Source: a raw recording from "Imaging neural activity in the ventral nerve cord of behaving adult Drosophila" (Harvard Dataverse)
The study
The authors open the dorsal thorax of adult flies, removing flight muscle and part of the gut, to image the nerve cord and neck connective by two-photon microscopy while the tethered fly moves its legs on an air-supported ball.

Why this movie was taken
It is one whole trial of many, collected to learn when Moonwalker Ascending Neurons (MANs), which project from nerve cord to brain, are active. The line labels a dorsal and a ventral pair. Left: x-z cross-section of the connective, 0.104 µm/px horizontally, depth vertical (scale unknown); cyan GCaMP6s (calcium), red tdTomato (activity-independent), white both. Spots are not individually identified; left/right is unrecorded. Changes shared by both colours suggest tissue motion, which is uncorrected. Right: infrared side view; yellow is a computed tint on moving pixels. 300 frames, 0.821 s apart, 0-245.4 s; each left image averages two scans and each right image is one snapshot, so steps and walking direction are not resolved. Air puffs at 101.3 and 105.3 s; otherwise behaviour is spontaneous. No control group.

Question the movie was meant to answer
Does calcium in the labelled axons change during the trial, and if so, how does this relate to the fly's movements?

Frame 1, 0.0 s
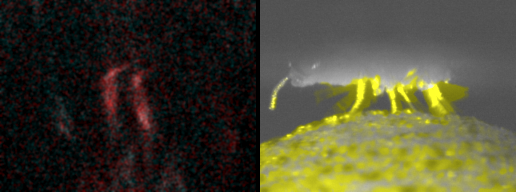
Moonwalker Ascending Neurons have cell bodies in the ventral nerve cord and send axons through the neck connective to the brain, so they are placed to tell the brain what the leg circuits and body are doing. Here those axons are cut in cross-section: two main profiles sit side by side, probably one on each side of the midline, each drawn out in depth. The poorer axial resolution of two-photon imaging contributes to that stretch, so I cannot separate the dorsal and ventral pairs. When an axon fires, calcium enters and GCaMP6s brightens over a fraction of a second, then fades over a second or more; tdTomato stays constant and shows where the axon is. The trial asks whether GCaMP rises relative to tdTomato, and with which movements, spontaneous or puff-evoked.

At the start, both axon profiles are dominated by tdTomato, with only slight GCaMP in the paler patches, most evident in the deeper part of one profile. Calcium is therefore probably low, near baseline. Yet the fly is not at rest: several legs and much of the ball surface register motion, suggesting it is stepping and turning the ball. If so, leg movement alone need not strongly activate these axons, though one frame cannot settle this. The faint streak lateral to them could be other tissue or autofluorescence.

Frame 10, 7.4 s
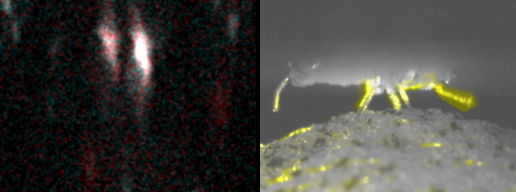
Calcium rises in the Moonwalker ascending axons late in this interval, beginning while the fly still drives the ball and peaking as it stops. Through 4.9 s both profiles stay dominated by tdTomato while the fly sweeps its legs and the ball moves, which supports the earlier inference that leg movement alone need not excite these cells. GCaMP starts to gain at 5.7 s and has about doubled relative to tdTomato by 6.6 s, with the legs still moving. At 7.4 s the gain is greater still and one axon is saturated; the ball is now nearly still, and a raised limb at one end of the body is the most obvious mover.

Because the gain on both sides precedes the stop by about two frames, stopping cannot be its first cause. It fits spiking in a bilateral pair, perhaps tied to some effort or adjustment near the end of the bout. The side difference is uncertain: tdTomato brightens too, and the axons shift shallower and become more compact, so tissue motion contributes to the brightness. This is one event, so its link to behaviour remains a hypothesis.

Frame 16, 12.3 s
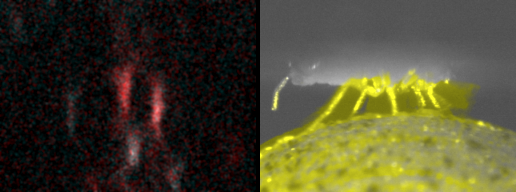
Calcium in the two Moonwalker axon profiles falls back toward baseline while the fly stands still. GCaMP fades relative to tdTomato from 7.4 s, losing most of its excess with a time constant of about 2 s, and by 10.7 s both profiles are again mostly tdTomato. The brighter axon stays pale longest. Because the profiles drift only a little during this smooth fade, it is probably real calcium clearance after a brief burst, which strengthens the case that the 7.4 s rise was neural. Limbs at one end keep moving to 10.7 s, perhaps grooming, while the ball is still. Neither this limb movement nor standing is therefore enough to sustain activity.

At 11.5 s the fly abruptly resumes vigorous leg movement and drives the ball, yet these profiles stay tdTomato-dominated through 12.3 s. They bend and move deeper, so the body movement is probably displacing the connective. Paler spots emerging below could be the ventral pair, but movement into the imaging plane could reveal them without any calcium rise.

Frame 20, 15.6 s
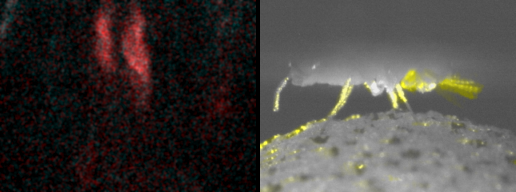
The Moonwalker axons show no clear calcium rise through several seconds of vigorous leg movement, or as the fly stops. Until 14.8 s the legs sweep and the ball turns, while both main profiles stay dominated by tdTomato. By 15.6 s the ball is almost still and the profiles remain so, which weakens the idea that stopping alone triggers these axons, although a delayed rise is still possible.

The dominant change is mechanical: the profiles break up and appear doubled during movement, probably because the connective shifts within and between the averaged scans. They become smooth and move to a shallower position once the ball stops. The deeper pale spots are visible in much of the bout, then vanish with that shift, favouring displacement over a ventral-pair calcium response. Raised limbs at one end of the body keep moving, perhaps rubbing or grooming; whether these are forelegs or hind legs is unclear in this view.

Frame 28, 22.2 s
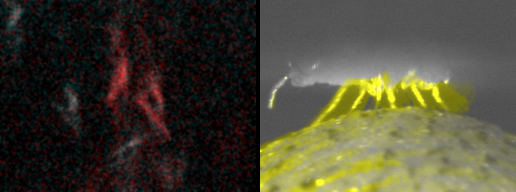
The Moonwalker axons stay near baseline while the fly stands and limbs at one end of its body keep moving, probably grooming, and again as it launches into vigorous leg movement. No delayed rise follows the stop at 15.6 s: both main profiles remain tdTomato-dominated through 20.5 s with the ball still. This further weakens stopping, or this limb movement, as a sufficient trigger for the 7.4 s event. By 21.3 s the legs sweep and the ball turns rapidly, yet GCaMP does not clearly gain on tdTomato in either profile by 22.2 s.

Each profile splits or bends as movement begins, and the pale lateral spot doubles alongside them at 21.3 s, suggesting that the connective shifts as a unit between averaged scans. That spot was already present during standing, and its mixed signal could come from autofluorescent tissue or another labelled process. The deeper pale streak at 22.2 s, when the axons also bend, is more likely displaced into view than newly active.

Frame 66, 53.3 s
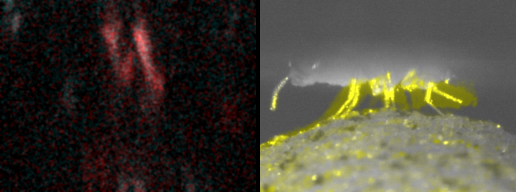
The Moonwalker axons fire strongly as a bilateral pair twice here, both times as the fly is moving. In the first event GCaMP overtakes tdTomato in both profiles at 23.0 s, about 1.6 s after the ball began to turn, and peaks within a second. It surges again at 29.5 s in renewed vigorous movement, then fades from 30 s although the legs sweep until 33.6 s; by 37.8 s, with the fly standing, tdTomato dominates. The GCaMP-rich view at 27.1 s falls in a one-frame pause inside this event, so it is a falling signal rather than activity produced by standing. The smooth profiles at 27.1 and 37.8 s show that displacement explains the difference poorly.

The second event begins at 41.9-42.7 s, with the start of a bout after a quiet stand. It stays high to 46 s, as the bout ends, and decays through the next bout to baseline by 51.7 s. The lateral spot keeps its balance of the two signals, favouring real calcium entry; a deep GCaMP spot brightens with little tdTomato change and could be the ventral pair or out-of-focus signal.

At 23.0 s and through 42.7-45.1 s the slender process hanging from the other end of the body swings toward the ball, suggesting that a body bend or effort accompanies these bursts. Vigorous movement without it, as at 50-53 s, leaves the axons quiet.

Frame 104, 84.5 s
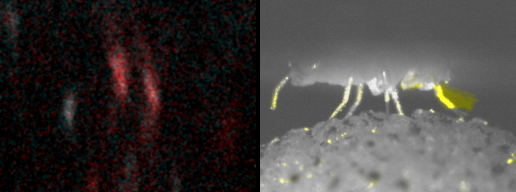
The Moonwalker axons are recruited twice more as a bilateral pair, and both rises begin while the legs and ball are moving. The first starts at 56.6 s as the ball slows after seconds of vigorous movement, and GCaMP dominates both axons by 57.4 s. It stays high, through short stops and restarts, until about 62.4 s, so the modest GCaMP at 64.0 s is the tail of this event. At 84.5 s the axons lie at a similar depth to that at 58.3 s, beside the same lateral spot, but tdTomato dominates, so position does not explain the difference.

The second rise starts at 71.4 s, as the legs move and the ball turns, and peaks at 73.9 s when the ball has almost stopped. It then decays with a time constant of about 2 s in a motionless stand. The axons look brightest at 73.9 s partly because they sit shallower, where tdTomato brightens too; relative to tdTomato, the 59-62 s rise is larger. The stand therefore shows calcium clearance, not firing independent of movement.

The slender process at the other end of the body swings toward the ball at 56.6 s and increasingly over 71.4-73.9 s. In other work Moonwalker ascending neurons respond most prominently to pushing on the ball and backward walking, and less to forward walking [PMC10076225]. A push against the ball would fit, though these views do not show force or walking direction.

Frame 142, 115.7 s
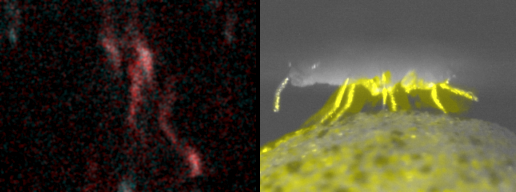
The Moonwalker axons give one small bilateral rise, then stay near baseline through a long stand and both puffs. GCaMP about doubles relative to tdTomato in both profiles at 87.0-87.8 s, at the end of a short bout, and fades by 91 s. Until 100.9 s the ball is still and limbs at one end move, probably grooming, while tdTomato dominates. The axons brighten around 95 s as they shift shallower without a matching GCaMP gain, so position explains that change.

After the first puff at 101.3 s the fly turns the ball by 101.8 s, pauses, and from 105.0 s, around the second puff, launches a sustained bout to 113.3 s. The air probably triggered these movements, but GCaMP rises only slightly and drifts back by 110 s. Since a strong event takes several seconds to fade, one comparable to those before should have been seen after either puff. The slender process at the other end of the body swings toward the ball after the first puff without a burst, so that posture is not sufficient either.

GCaMP gains modestly in both axons from 113.3 s and is still slight at 115.7 s as vigorous movement resumes, with one profile smeared far into the depth. This hints at bilateral recruitment at the edge of a new event.

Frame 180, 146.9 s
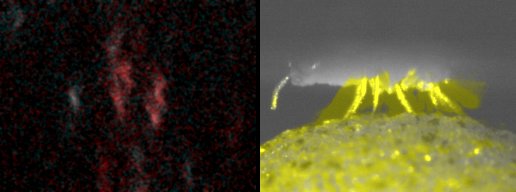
The Moonwalker axons stay active for about 25 s of almost continuous movement, the longest recruitment so far. GCaMP overtakes tdTomato in both axons at 116.5 s, one frame after the legs resumed vigorous movement, and stays dominant with fluctuations to about 124.7 s. It then holds an intermediate level from 126 to 134 s, through a short stop at 131.3 s, before a second surge at 135.4-137.1 s that nearly saturates both profiles. The fly stands from 137.9 s, and calcium clears over the next 5-7 s; the intermediate view at 120.6 s and the low one at 142.0 s are therefore points within one long event and its decay. By 146.9 s tdTomato dominates although a new bout has begun.

The lateral spot stays faint during the surge, which argues against general brightening. At 131.3 and 142.0 s the axons stand at nearly the same depth but differ in GCaMP, so displacement is not the cause. Diffuse GCaMP below them could be ventral-pair activity or out-of-focus signal; the long deep streak at 135.4 s is an axon smeared by motion during the scan.

The event begins 11 s after the last puff, when calcium had been low through the puff-evoked bout, so it is probably not a direct puff response. The slender process at the far end swings toward the ball at 116.5 s and stays there for much of the event, which fits sustained effort or a held posture better than stepping alone.

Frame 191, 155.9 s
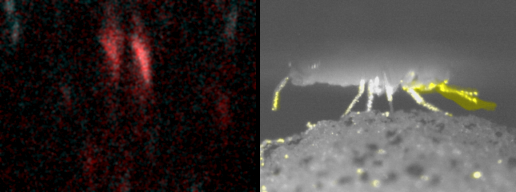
The Moonwalker axons stay near baseline through a sustained bout of leg movement, two brief lulls and the stop that ends the bout. The legs sweep and the ball turns until 150.2 s. Ball motion nearly ceases at 151.0 s, is vigorous at 152.7 s, stops at 153.5 s, is vigorous again at 154.3 s, and has stopped by 155.9 s, with mainly the limbs at one end still moving. tdTomato dominates both profiles throughout. A burst as large as that at 136.2 s would have left several seconds of raised GCaMP, so none occurred, though a small one could be lost in the distortion. This further weakens stepping, restarting or stopping as sufficient triggers.

The branch-like shapes at 148.6 and 150.2 s are probably motion during scanning, because smooth profiles return at 151.0 s. At 155.9 s both axons sit shallower and one is brighter in tdTomato without a matching GCaMP gain, while the lateral spot nearly disappears. The connective has probably shifted as the body settled, as after earlier stops.

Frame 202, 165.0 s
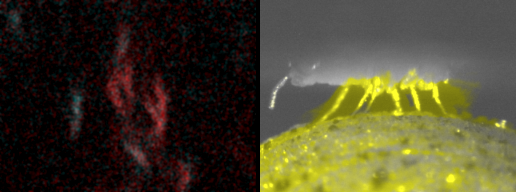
The Moonwalker axons stay near baseline while the fly stands and moves the limbs at one end, and again as it resumes vigorous leg movement. Those limbs reach outward at 155.9 s, draw in by 159.2 s, are almost still at 160.9 s, then make small movements that could be leg rubbing. tdTomato dominates both axons throughout, so none of these phases is enough to recruit the pair. From 164.1 s the legs sweep and the ball turns, with no clear GCaMP gain by 165.0 s. The paler shallow end of one axon was already forming at 161.7 s, so it is weak evidence for a response to this bout, although a delayed rise remains possible.

The axons move deeper as the limbs draw in, suggesting that posture shifts the connective, and the lateral spot returns. Faint deep streaks are present during this quiet stand as well as in bouts, so displacement explains them better than a ventral-pair burst.

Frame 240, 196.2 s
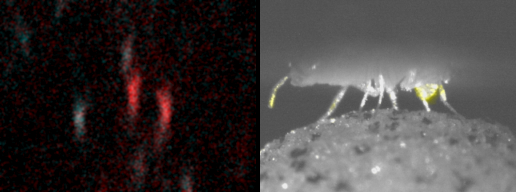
The Moonwalker axons fire together from 175.6 s, well inside a bout that began at 164.1 s, so about 11 s of vigorous leg movement passes before this strong rise. GCaMP gains slightly and unsteadily from 171.5 s, overtakes tdTomato in both axons at 175.6 s and peaks at 176.5 s. At 175.6 s several legs are bunched under the body and the ball slows briefly; the slender process at the other end had swung toward the ball at 174.0 s and remains there through the burst. That fits a postural adjustment or push better than stepping itself, though force is not visible. The lateral spot gains little GCaMP, and a deep GCaMP-rich patch could be the ventral pair or shifted tissue.

Calcium falls quickly to an intermediate level by 179.7 s but then holds there through a lull in ball motion until about 183.8 s, longer than clearance alone predicts, so weaker firing probably continued. By 185.5 s it is low again, although the fly moves vigorously until 192.0 s. At 191.2 s the axons are as shallow as at 180.6 s, and a limb similarly reaches outward, yet GCaMP is low, so neither displacement nor that reach explains the earlier signal. The pair remains near baseline as the fly stands from 192.9 s, with small limb movements at one end, perhaps grooming.

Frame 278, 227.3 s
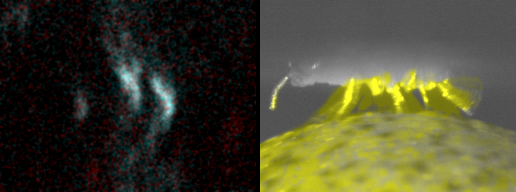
The Moonwalker axons fire together twice more, each time after the fly has begun a bout. They stay near baseline through the stand to 205.2 s and during the first seconds of leg movement from 206.0 s. GCaMP then rises abruptly at 209.3 s, about 3 s into the bout; the tdTomato-rich and GCaMP-rich parts of the profiles in that view suggest a change between, or during, its two scans. It peaks at 210.1 s, remains dominant to 214 s, is intermediate at 216.7 s, and is low again by 222.4 s, when the fly stands. A slight rebound at 219.1 s comes as the fly stops and is small.

The fly moves again at 224.1 s, and GCaMP follows from 225.7 s, dominating both axons by 226.5 s. The 227.3 s view is therefore the crest of a new burst, not leftover calcium. At 206.8 and 227.3 s the fly moves vigorously and one axon bends in much the same way, yet only the later view is GCaMP-rich. The lateral spot gains no GCaMP at either rise, which also argues against displacement. Diffuse deep GCaMP could be ventral-pair or out-of-focus signal.

Both rises lag the start of ball motion by 1.6-3 s, and in both the ball slows a little as GCaMP climbs. A brief action within the bout, such as a push or a change of direction, may recruit the pair, but neither is resolved here.

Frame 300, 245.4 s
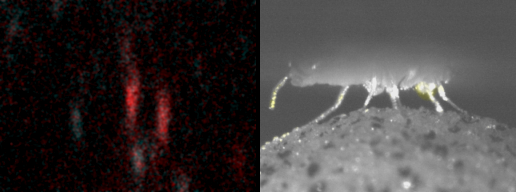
The Moonwalker axons return to baseline over about 9-12 s, while the fly is still moving for most of that time. GCaMP dominates both at 227.3 s and is intermediate at 230.6 and 233.1 s, with one axon still GCaMP-rich, then weakens by 236.4 s as the ball slows. A single burst should have cleared sooner, so weaker firing probably continued. By 239.7 s the legs sweep and the ball turns vigorously, yet tdTomato dominates, again separating movement from recruitment. The pair stays low as the fly stands from 241.3 to 245.4 s, with small movements of limbs at one end.

The deeper pale spot is steady during this stand while the main axons are quiet, so its presence alone need not report activity.

Across the trial, the two sides rise together repeatedly. Every main rise begins in a view with the legs and ball in motion, and calcium mostly declines during standing, but many bouts bring no rise. Calcium therefore does change in these axons, and it is tied to something that happens within some bouts; the exact trigger remains unresolved in one uncontrolled trial.

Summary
Moonwalker ascending neurons carry nerve-cord signals to the brain, and their axons are seen here in neck-connective cross-section. GCaMP6s gaining on constant tdTomato reports calcium entry, probably from spiking. The two main profiles, probably left and right axons, rest at a low level and rise together, several-fold in the larger events. A small first rise starts at 5.7 s and peaks at 7.4 s. Large events begin at 23.0, 41.9, 56.6, 71.4, 116.5, 175.6, 209.3 and 225.7 s, with further surges at 29.5 and 135.4 s; the 116.5 s event keeps calcium raised for about 25 s. A small rise comes at 87.0 s. After isolated bursts calcium clears with a time constant of about 2 s; longer events probably include continued firing. Meanwhile the fly alternates between vigorous leg bouts and stands with limb movement at one end, probably grooming. Both puffs are followed by movement but no strong calcium rise. Bouts distort and displace the connective. By 245.4 s the fly stands and the axons are quiet.

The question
Partly answered. Calcium does change, on both sides together. Displacement explains it poorly: axons at similar depth differ in GCaMP (27.1 and 37.8 s, 131.3 and 142.0 s), and the lateral spot keeps its balance of the two signals throughout.

Every large rise begins while the legs and ball are moving, usually a few seconds into a bout or as the ball slows. GCaMP-rich views during stands (27.1, 57.4-58.3, 73.9-76 s) belong to events that began in movement. Raised GCaMP is about 2.5 times as common in views with ball motion as in views with less or none, yet many bouts bring no rise (11.5-14.8, 105.9-112.4, 146.9-150.2, 164.1-170.7, 238.0-240.5 s). Stepping, stopping, standing, limb movement at one end and the puff-evoked bout are each insufficient. In other work these neurons respond most to pushing on the ball and backward walking, and less to forward walking [PMC10076225]; a push or reversal within some bouts is my best guess, but force and direction are not visible here. The dorsal and ventral pairs cannot be separated.

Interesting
1. Bursts coincide with a movement at one end of the body. The slender process hanging opposite the grooming limbs swings toward the ball as most large rises begin (clearest at 23.0, 56.6, 71.4-73.9 and 116.5 s), more than chance alignment predicts, and it also sits nearer the ball than chance predicts at rises in two other trials of this fly. It may report a body bend during pushing. Swings at 101.8, 155.1 and 191.2 s bring no burst, its identity is unknown, and the test covers one fly, so confidence is moderate for the association and low for its cause. Measure body bending and force on the ball with high-speed video while imaging.

2. Both axons rise together at every clear event, with closely matched time courses. They may share input or be coupled, sending the brain a whole-body state rather than a side-specific signal. I am confident of synchrony at this resolution, not of its cause. Record both cells electrically, or silence one side.

3. A deep spot gains GCaMP, with little tdTomato change, when the main axons do. The ventral pair may fire with the dorsal pair, or out-of-focus light from bright axons may reach it. Confidence is low. Image a line labelling only one pair, or photobleach the main axons and look again.

